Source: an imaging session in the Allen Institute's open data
# Motor cortex when the water comes anyway: a quiet target neuron and two cells that reverse

One neuron in a mouse's motor cortex was put in charge of the animal's water. The brighter its calcium signal, the faster a spout travelled toward the mouth. The mouse collected water on 200 of 206 trials, even though the task was made harder in ten steps. Yet the neuron almost stopped producing bursts 12 seconds after the task began. Its steady background glow was enough to move the spout.

The session therefore shows something it was not designed to show: how the upper layers of motor cortex behave over 38 minutes in which reward approaches by itself and the animal's drinking bouts shorten. The cells did not keep fixed roles. One that anticipated licking dropped out. Two others dimmed as the water arrived early in the session and brightened at that same moment later on, in step with a change in how the brain itself moved. When water returned after each of two runs of misses, it recruited more cells than any other reward.

## The circuit and the task

The cells lie 150 micrometres deep in primary motor cortex, in the upper part of layer 2/3. Excitatory neurons in this layer combine sensory and thalamic input with input from each other, and they feed the deeper neurons that project to the brainstem and spinal cord. Other work has shown that reward can train the firing of individual motor cortex neurons, in monkeys (Fetz, 1969) and in mice (Prsa and colleagues, 2017).

This mouse was a water-restricted, ten-month-old male whose excitatory neurons made the calcium indicator GCaMP8s. The indicator was tethered to ribosomes, which confines it largely to cell bodies (Grødem and colleagues, 2023). The experimenter picked 31 cells, which were imaged 58 times a second, for 104 seconds before the task and then throughout it. A "transient" here is a brief brightening of at least 40% above a cell's baseline, most likely a burst of spikes. Single spikes would mostly be missed.

Each trial began with a tone. The spout then had 10 seconds to travel 7 millimetres, at a speed set by how far the chosen cell, the conditioned neuron, was above a fixed brightness threshold. Once the spout arrived, a lick released water. At least three seconds later, once the neuron's signal had briefly dipped, the spout withdrew. The animal's training history is unknown, but it licked ahead of the water from the first trial, so the routine was probably familiar.

All measurements below come from this one session. Mechanisms are interpretations.

## The conditioned neuron went quiet

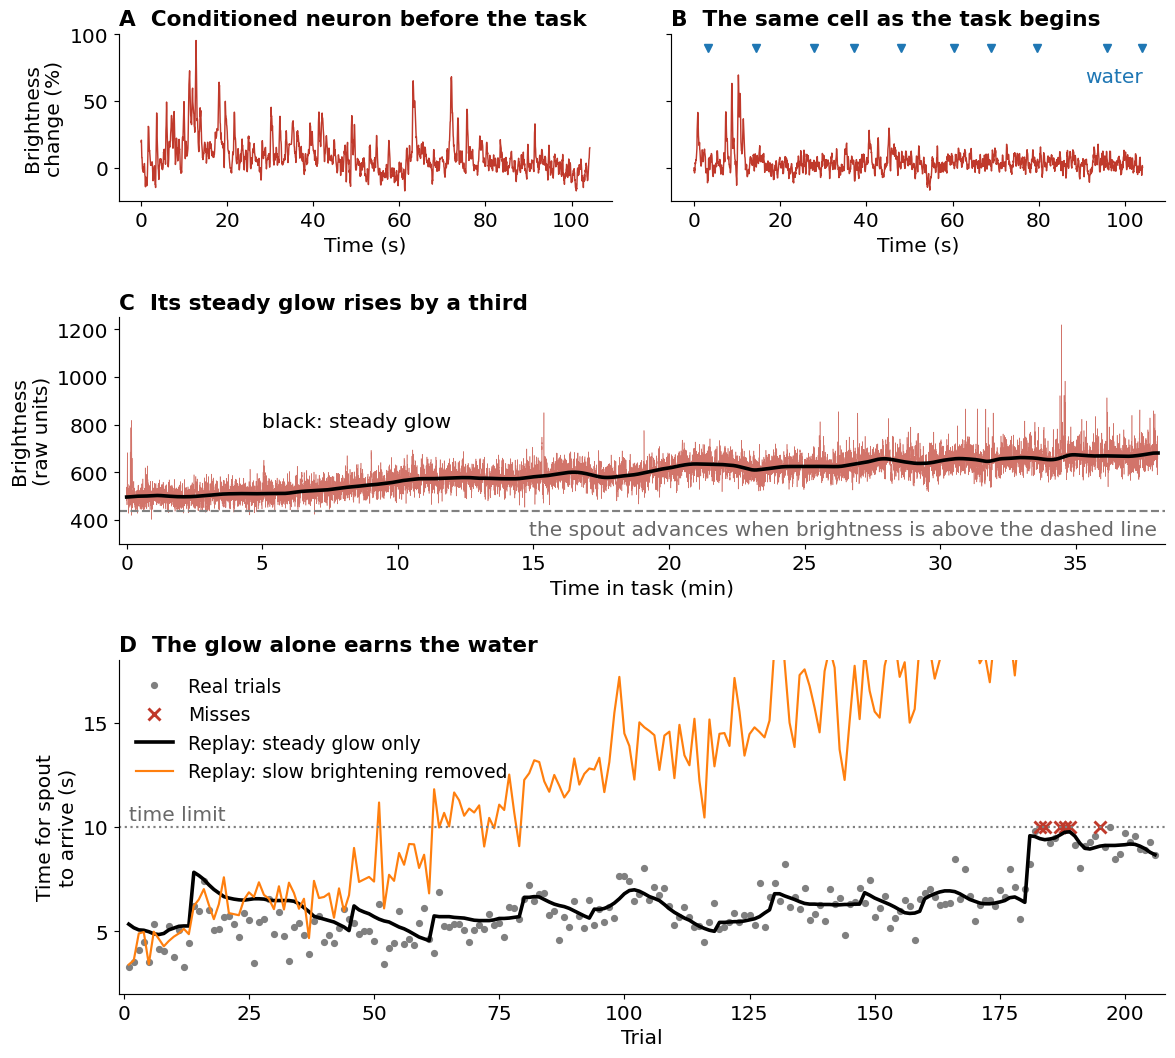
Before the task, the conditioned neuron was among the most active cells, with 14 transients in 104 seconds, or 8 a minute (panel A). It gave four more in the first 12 seconds of the task and then none for 15 minutes (panels B and C). Over the whole task it gave 11, or 0.3 a minute. The other 30 cells slowed only slightly, from an average of 1.7 to 1.4 transients a minute.

A cell chosen while it happens to be lively will tend to look quieter afterwards, and that may explain part of the fall. But the five other cells that were most active beforehand each kept at least 15% of their rate, whereas this one kept about 4%. The silence also began too abruptly for a slow loss of focus, and the cell later proved able to brighten by 93%.

A plausible explanation is that this neuron is driven in the state the mouse occupies between tasks, and loses that drive, or is inhibited, once the animal settles into waiting and drinking. Nothing in the task opposed this, because silence cost no water.

## Its steady glow earned the water

The threshold lay below the cell's ordinary brightness, so the spout crept forward whether or not the cell burst. That steady glow supplied about 98% of the drive to the spout. It also rose by 35% during the session, which nearly quadrupled its margin over the threshold. Meanwhile the spout's sensitivity was lowered in ten steps, 6.6-fold in all. The two changes partly cancelled, and the typical approach lengthened from 4.1 seconds in the first 13 trials to 9.3 seconds in the last 26.

Replaying the task from the recorded signal shows what mattered (panel D). The full signal earns 203 rewards, close to the real 200. The slow glow alone, with every transient erased, earns all 206. With the transients kept and the slow brightening removed, the count falls to 64, with none after trial 79.

The brightening was probably mostly optical. The other cells brightened too, by a median of 21%, while the image slid sideways by about 16 micrometres. A gradual rise in steady firing cannot be excluded.

Two observations leave room for a little real control. During the first 150 trials the cell was about 2% brighter while the spout approached than between trials, and the timing of its fluctuations saved about a tenth of a second per trial. Smaller calcium events also became more common in the last third of the session. However, the 2% advantage disappeared in the late trials, when it would have been most useful, and it is small enough to come from brain movement. This session gives no good evidence that the neuron was trained.

## Three cells divide up the first lick

Activity was sparse. The median cell gave 0.7 transients a minute, and five cells produced half of the roughly 1,600 transients. Of the 19 cells active enough to judge, 8 preferred a particular part of the trial more than time-shifted copies of their own activity did. Across the population, transients were most frequent around the spout's arrival, at 1.7 times their average rate. Three of the five busiest cells formed a sequence there.

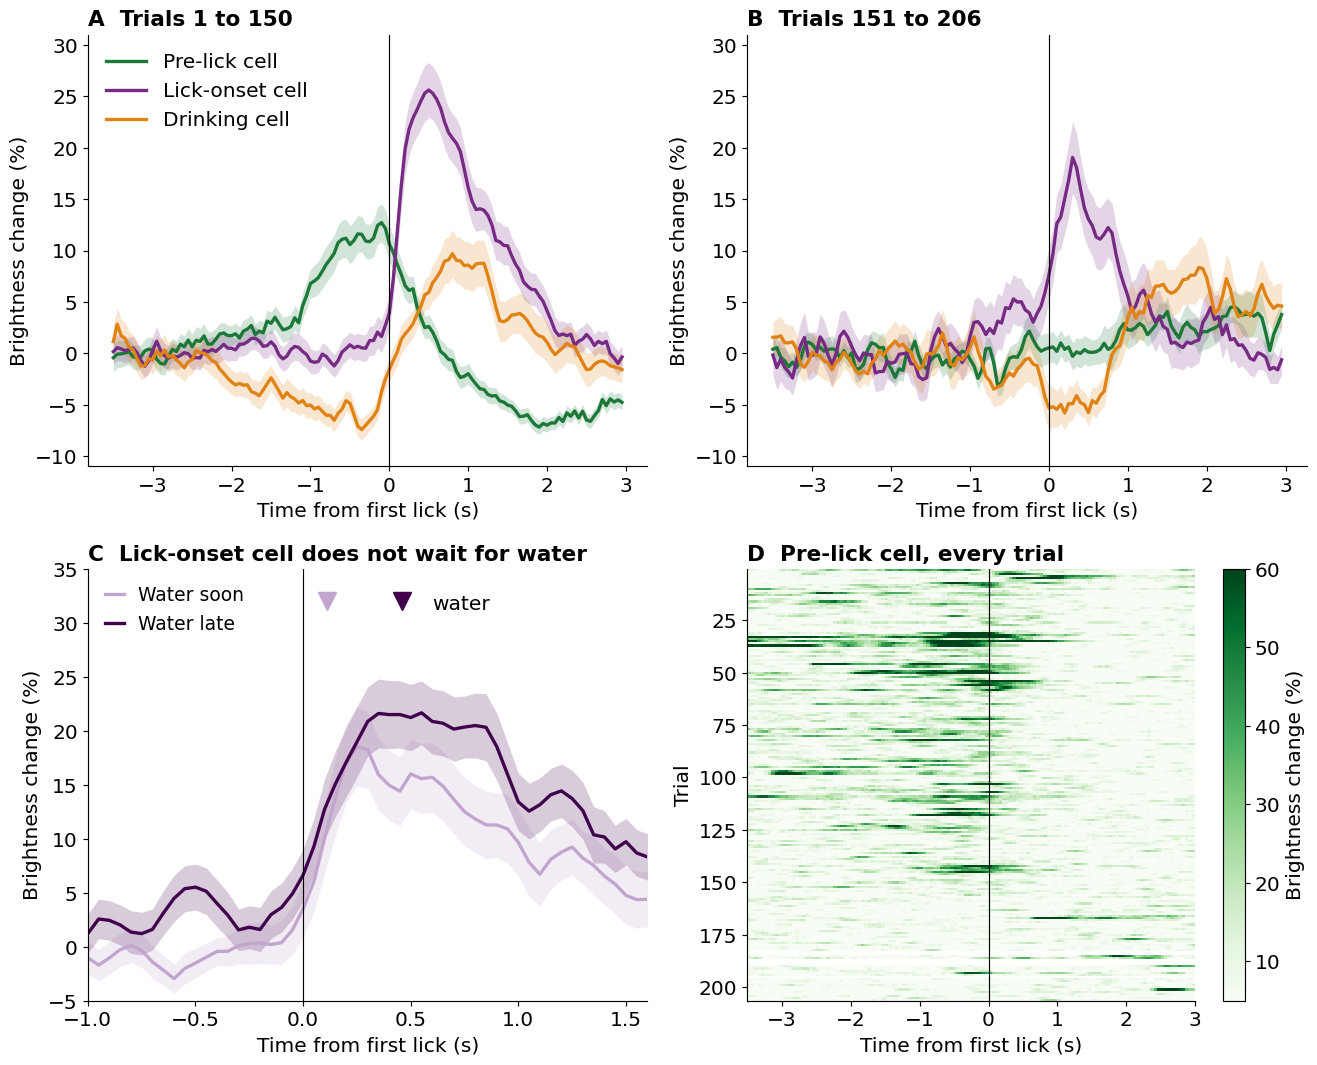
Over the first 150 trials, a "pre-lick cell" reached half of its rise 1.0 second before the tongue first touched the spout, which then still had about 1.6 millimetres to travel (panel A; shading shows standard errors). It peaked at 13% just before contact and fell below its earlier level during drinking. It was not counting time from the tone. On fast trials, with the first lick at 4.5 seconds, it led by 0.8 seconds. On slow trials, with the lick at 6.4 seconds, it led by 1.1.

A "lick-onset cell" took over at contact. It was halfway up within about 0.1 seconds and peaked at 25%. It might pass for a reward cell, but the mouse usually began licking before the spout had quite arrived, which separates the two events. Whether water followed the first lick by 0.11 or 0.46 seconds, the cell rose at the same moment, just under 0.1 seconds after the lick (panel C). It followed the action or the touch, and did not wait for the water.

A weaker "drinking cell" came last, peaking at 10% about 0.8 seconds after contact. Some nearly silent cells brightened by up to 6% at that time, so part of its rise may be tissue movement or background light. The sequence is an average over unreliable cells. The pre-lick cell gave a full transient on 30% of these trials and the lick-onset cell on 45%, with only two between trials 14 and 40.

Activity that builds before licking is well known in the more frontal part of mouse motor cortex, where it depends on a loop with the cerebellum (Zhu and colleagues, 2023). The pre-lick cell may receive such a preparatory signal. It could equally be responding to the spout brushing the whiskers, or to licks that fell short, since only tongue contact was detected.

## The anticipating cell dropped out while the mouse still anticipated

After trial 145 the pre-lick cell all but abandoned its role (panels B and D above). It had given a transient at the approach to the first lick on 45 of the first 150 trials, and did so on only 1 of the last 50 rewarded trials. Its average rise in the second before contact went from 10% to zero.

The image had by then slid about 8 micrometres, but the cell does not seem to have left view. It gave 13 transients late in the session, the largest doubling its brightness, nearly all at other moments. Nor had the whole sequence failed. The lick-onset cell still responded, with a peak of 19%, although the drinking cell's late rise was no larger than that of some nearly silent cells.

The mouse had not stopped anticipating either. Its first lick came 0.47 seconds before the water in late trials, compared with 0.25 seconds early on, partly because the spout was slower. What changed was its persistence. Licking after each drop lasted a median of 3.3 seconds in the first 60 trials and 0.8 seconds after trial 150, while bouts still began at nearly nine licks a second. This looks like growing satiety, although thirst was not measured.

Timely licking therefore did not need this cell's burst. One guess is that its input carries eagerness for the water, or a particular preparatory movement, and that this input weakened as the animal drank.

## Two cells reversed their response to the arriving water

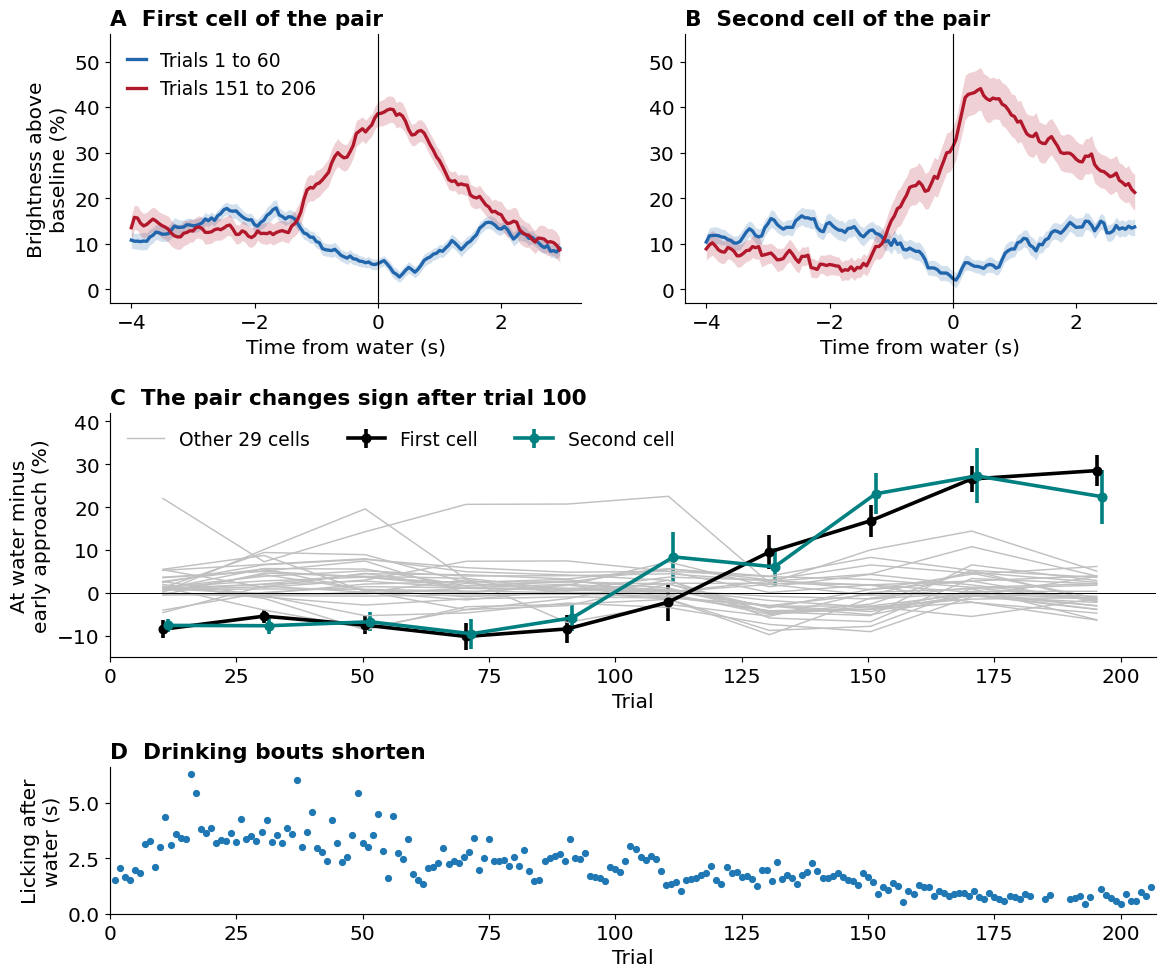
The other two of the five busiest cells changed the most. In the first 60 trials, both were 7% dimmer around the water than in the early part of the approach. After trial 150, both were about 25% brighter at that same point (panels A and B). The late response was positive on 45 of 50 trials in one cell and 43 of 50 in the other, compared with 13 and 12 of the 60 early trials.

The dip held steady for about 100 trials, and then the response crossed zero and grew over the next 70 (panel C). Each cell shifted by more than 30 percentage points. No other cell shifted by more than about 12 in either direction. The early dip and the late rise both began about a second before the water and were under way before the first lick, so neither starts as a response to taste.

The two cells behaved as partners. Apart from their average response and the fluctuations common to the whole field, they were the most strongly correlated of all 465 pairs in early, middle and late trials, with coefficients of about 0.3 to 0.5. Before the task they were nearly silent and uncorrelated. They appear to be separate cells, since their frame-to-frame noise was independent and about half of each one's transients occurred without the other's. The first cell was also about 65% brighter early in the task than before it, against 14% for the typical cell. That suggests sustained firing, which would give it something to be suppressed from.

Brain movement is the serious rival, because it reversed too. Along one axis the tissue shifted 1 to 2 micrometres one way at reward in early trials, and about 3 the other way in late trials. The slow slide of the image also gathered pace near trial 100. Late in the session the two cells averaged 11 to 14 points brighter when the tissue was displaced, even far from any reward. Allowing for movement moment by moment removes about half of the reversal and leaves late rises of 14% and 7%. Discounting the signal shared with other cells leaves 8 to 17%. That remainder, and single rises reaching about 90% in one cell and 160% in the other, suggest a real change in firing of uncertain size. The longer wait does not explain it, because the reversal held among trials of similar duration.

The reversed tissue movement is itself a clue, since it suggests that the mouse was using its body differently at the spout. Uninstructed movements are known to account for much of the activity in mouse cortex (Musall and colleagues, 2019). The most economical guess is that these two cells share an input related to a posture or movement, which the thirsty mouse suspended to drink and the sated mouse made as the spout came near. Their reversal did parallel the shortening of drinking bouts (panel D), but once that slow trend is set aside, bout length predicted little from trial to trial. Synaptic change is also possible, since both cells were repeatedly active near reward. Neither had any control over the spout.

## The pre-lick cell also answered an interrupted drink

The spout withdrew about 0.7 seconds before each tone. In the first 60 trials the pre-lick cell answered this with a rise of 12%, which was half complete within about a quarter of a second, before the tone sounded. In the last 56 trials the rise was gone.

Early in the session the mouse was still licking in the second before withdrawal on 87% of trials. Late in the session this was true on 7%. Within the first 150 trials, the cell rose by 11% when withdrawal cut licking short and by 1% when it did not. It was therefore probably responding to an interrupted drink or a reach after the departing spout. One guess is that its two responses reflect a single preference, for a spout that is wanted and just out of reach.

The lick-onset cell followed a different course. It rose by only 2% at withdrawal in the first 60 trials, by 8% in trials 61 to 150, and by under 3% afterwards. It responded at least as well when licking had already stopped, so something other than tongue contact can also drive it.

The reversing pair dipped at withdrawal early on, by 13% and 6%, but these dips deserve less trust than the rises. Several otherwise quiet cells dimmed at the same instant and the image briefly matched its reference less well, which points to a jolt of the tissue.

## One run of misses was quiet, and returning water recruited widely

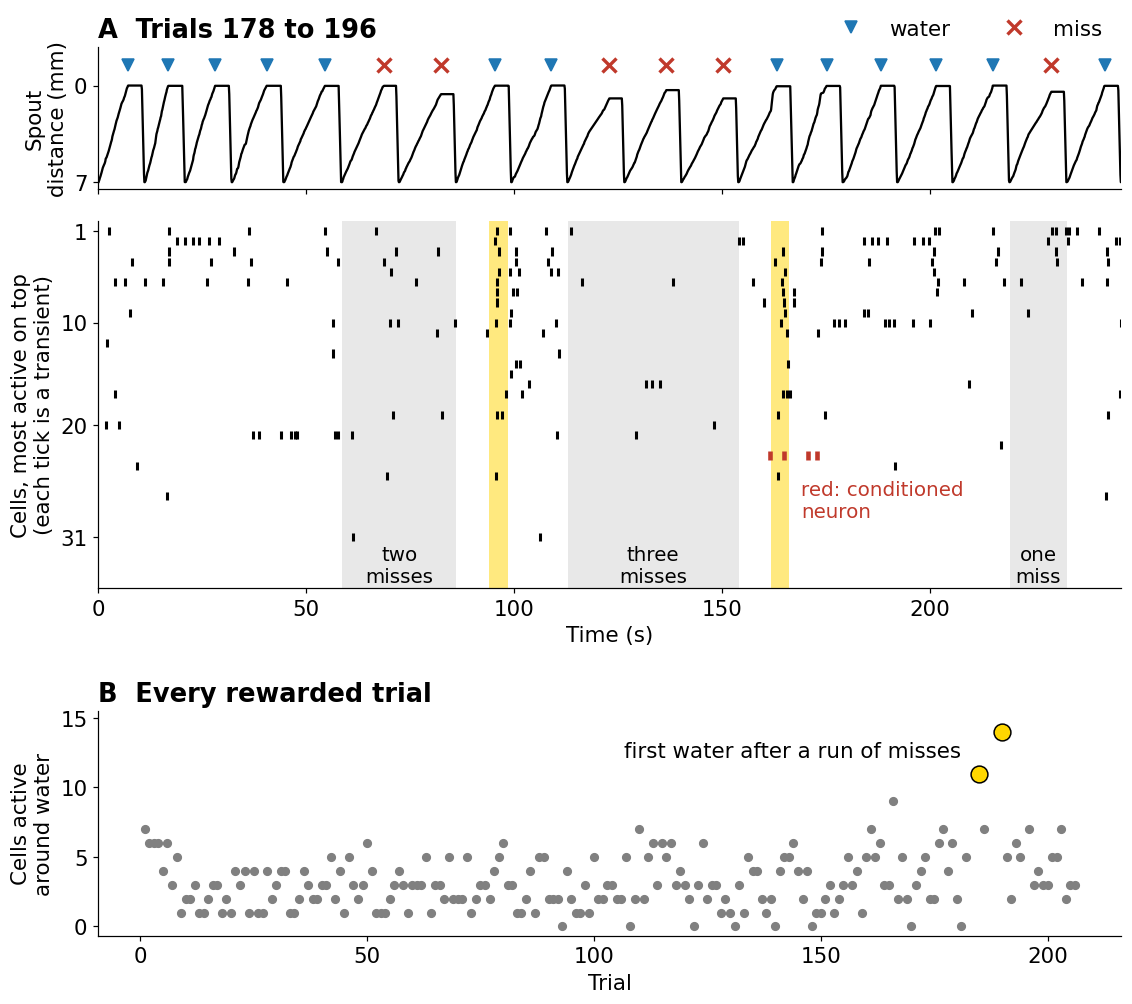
The last reduction in sensitivity, at trial 181, brought the approach close to the time limit. All six misses followed: a run of two, a run of three and a single one (panel A).

During the run of three, the spout stopped less than a millimetre short and the tongue never touched it. All 31 cells together produced 8 transients in 41 seconds, against 28 in a typical stretch of that length. The loss of 14% of the imaging frames in this period is too small to explain the difference. The brain also lay stiller than at any other time in the task. Missing the water was not enough to quieten the cells, however. On the other three misses the tongue did reach the spout, and the cells gave 23 transients, close to the 29 expected.

The first water after the two runs of misses recruited 11 and 14 of the 31 cells, counting from 1.5 seconds before the drop to 3 seconds after. These were the highest of all 200 rewards (panel B). The median was 3 over the session and 5 after trial 180. The conditioned neuron joined the second episode, with four transients on that trial and the next. Three came during the approach and sped the spout along, while the largest arrived 1.7 seconds after the water.

The brain moved unusually far on both occasions. However, the cells peaked at different times, and two other rewards with as much movement recruited only 4 and 5 cells. The margin is nonetheless slim. The reward after the single miss recruited 7 cells and one ordinary late reward recruited 9, and that one draws level once the brightening shared across the field is discounted.

Mice are known to move between engaged and disengaged states that track arousal and movement (Hulsey and colleagues, 2024). A plausible reading is that the animal briefly disengaged during the longer run, and that renewed water brought a surge of arousal and movement which lifted normally quiet cells above threshold. A true signal of surprise would look the same here. Two episodes, noticed after the fact, can only suggest either.

## What this says about the circuit

In this patch of layer 2/3, the response most closely tied to an action, the touch of the tongue, waxed and waned but was present both early and late. The responses in the second before that action did not last: one vanished and two changed sign within half an hour, while the mouse kept collecting its water. These cells seem to reflect how the animal meets a reward, although one session cannot separate growing satiety from a slowing spout and a drifting image. Changes like these, in cells that controlled nothing, could easily be taken for learning, as could a 97% success rate earned by a neuron that had almost stopped bursting.

